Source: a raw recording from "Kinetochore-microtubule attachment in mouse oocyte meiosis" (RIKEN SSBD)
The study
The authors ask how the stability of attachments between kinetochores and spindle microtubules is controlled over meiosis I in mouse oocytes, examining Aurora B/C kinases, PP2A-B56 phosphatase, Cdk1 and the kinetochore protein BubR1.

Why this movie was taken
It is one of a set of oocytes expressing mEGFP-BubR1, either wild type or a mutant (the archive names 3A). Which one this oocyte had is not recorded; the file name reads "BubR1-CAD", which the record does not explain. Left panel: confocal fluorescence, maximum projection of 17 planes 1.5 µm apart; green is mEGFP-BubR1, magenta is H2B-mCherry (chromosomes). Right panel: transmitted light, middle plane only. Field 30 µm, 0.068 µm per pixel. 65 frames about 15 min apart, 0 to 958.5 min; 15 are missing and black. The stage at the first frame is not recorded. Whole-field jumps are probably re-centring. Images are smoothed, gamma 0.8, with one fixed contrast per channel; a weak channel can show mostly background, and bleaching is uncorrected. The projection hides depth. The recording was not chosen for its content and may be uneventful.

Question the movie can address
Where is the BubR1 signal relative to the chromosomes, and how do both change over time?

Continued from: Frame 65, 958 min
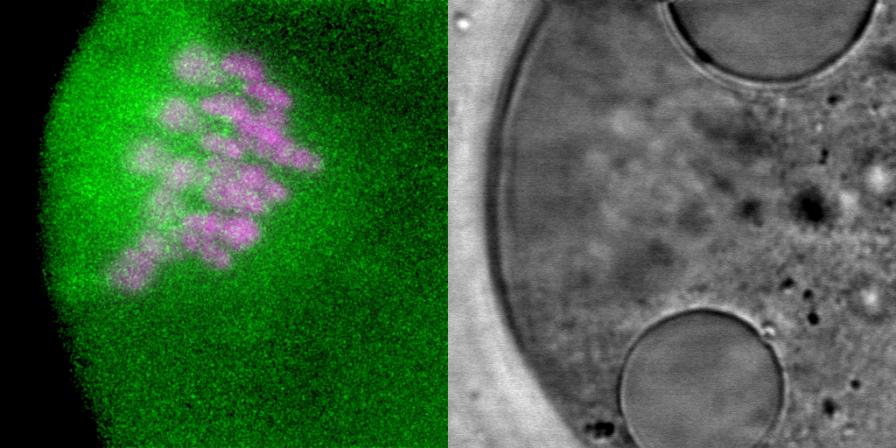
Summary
The mouse oocyte leaves prophase arrest, captures its bivalents on a self-organized spindle and aligns them, but does not separate homologues while recorded. Its germinal vesicle, intact at 0 min, breaks down between 15 and 30 min, presumably driven by Cdk1, as chromatin condenses. mEGFP-BubR1 appears at probable kinetochores by 45 min. By 105 min about 18 separate bivalents ring a central region, kinetochores mostly inward, as if carried on a growing microtubule ball. From about 135 min the ring becomes a belt while the diffuse BubR1 zone elongates, suggesting spindle bipolarization; microtubules are unlabelled. Between 165 and 285 min many bivalents stretch in parallel with foci at opposite ends, supporting bi-orientation under tension. Balanced kinetochore pulling and arm ejection probably bring outliers back, giving a recognisable plate by 329 min, tightest edge-on at 509 min. Later spreading is largely explained by tilt, as the spindle or oocyte turns from about 434 min. After 659 min the spindle axis swings to point nearly at the cortex, without the chromosomes coming closer to it. At 958 min, about 15.5 hours after breakdown, homologues remain joined, with no visible anaphase or polar body.

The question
Largely answered for position, partly for amount. BubR1 begins in patches beside chromatin, not at resolved kinetochores (0-15 min). After breakdown it forms foci at chromosome edges, facing the shared centre at 60-105 min, then at opposite, pole-facing ends of many bivalents by 285 min. Foci still line both plate edges at 509-524 min.

The foci keep their brightness above the local pool to about 285 min, then weaken: roughly a quarter lower at 404 min, about half at 509-524 min in an equally clear edge-on view, and barely distinguishable from noise at 734 min and again at 929-958 min. The chromosome label hardly dims and the diffuse pool brightens, so reduced enrichment at kinetochores is more likely than depth or bleaching alone, though tilt and the brighter pool exaggerate it. The absolute amount left is unknown. The movie cannot distinguish wild type from mutant, or measure attachment stability, PP2A-B56 recruitment or checkpoint activity.

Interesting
1. Anaphase is absent about 15.5 hours after breakdown, against 7-9 h in other mouse oocytes (PMC6168559), although kinetochore BubR1 fades. Two sister oocytes in this set separated homologues by 389 and 464 min, so imaging stress alone is a weak explanation; checkpoint signalling, excess or altered BubR1, or a poorer oocyte could hold it. Absence is firm within view; cause is unknown. Test with Mps1 inhibition, securin or cyclin B1 reporters, and unimaged or H2B-only controls.

2. Diffuse mEGFP-BubR1 becomes much brighter than at 0 min, strongest on the cortical side from 599 min, where one half of the spindle faces the cortex. Continued synthesis could raise the total, while the asymmetry could reflect local retention, organelle exclusion or one spindle half lying nearer the objective. I am fairly sure of the brightening, less of its meaning, given depth and autofluorescence. Compare with free mEGFP and an uninjected oocyte, block translation, and use photobleaching recovery to test retention.

3. Two BubR1 patches beside nuclear chromatin vanish at envelope breakdown. Two sister oocytes have similar patches out in the cytoplasm, and in one they outlast breakdown, so these are probably cytoplasmic accumulations, aggregated or stored protein, rather than centromeres. Their disappearance here is clear; identity is not. Stain endogenous BubR1 with centromere, lamin and microtubule-organizing-centre markers, using optical sections rather than projections.

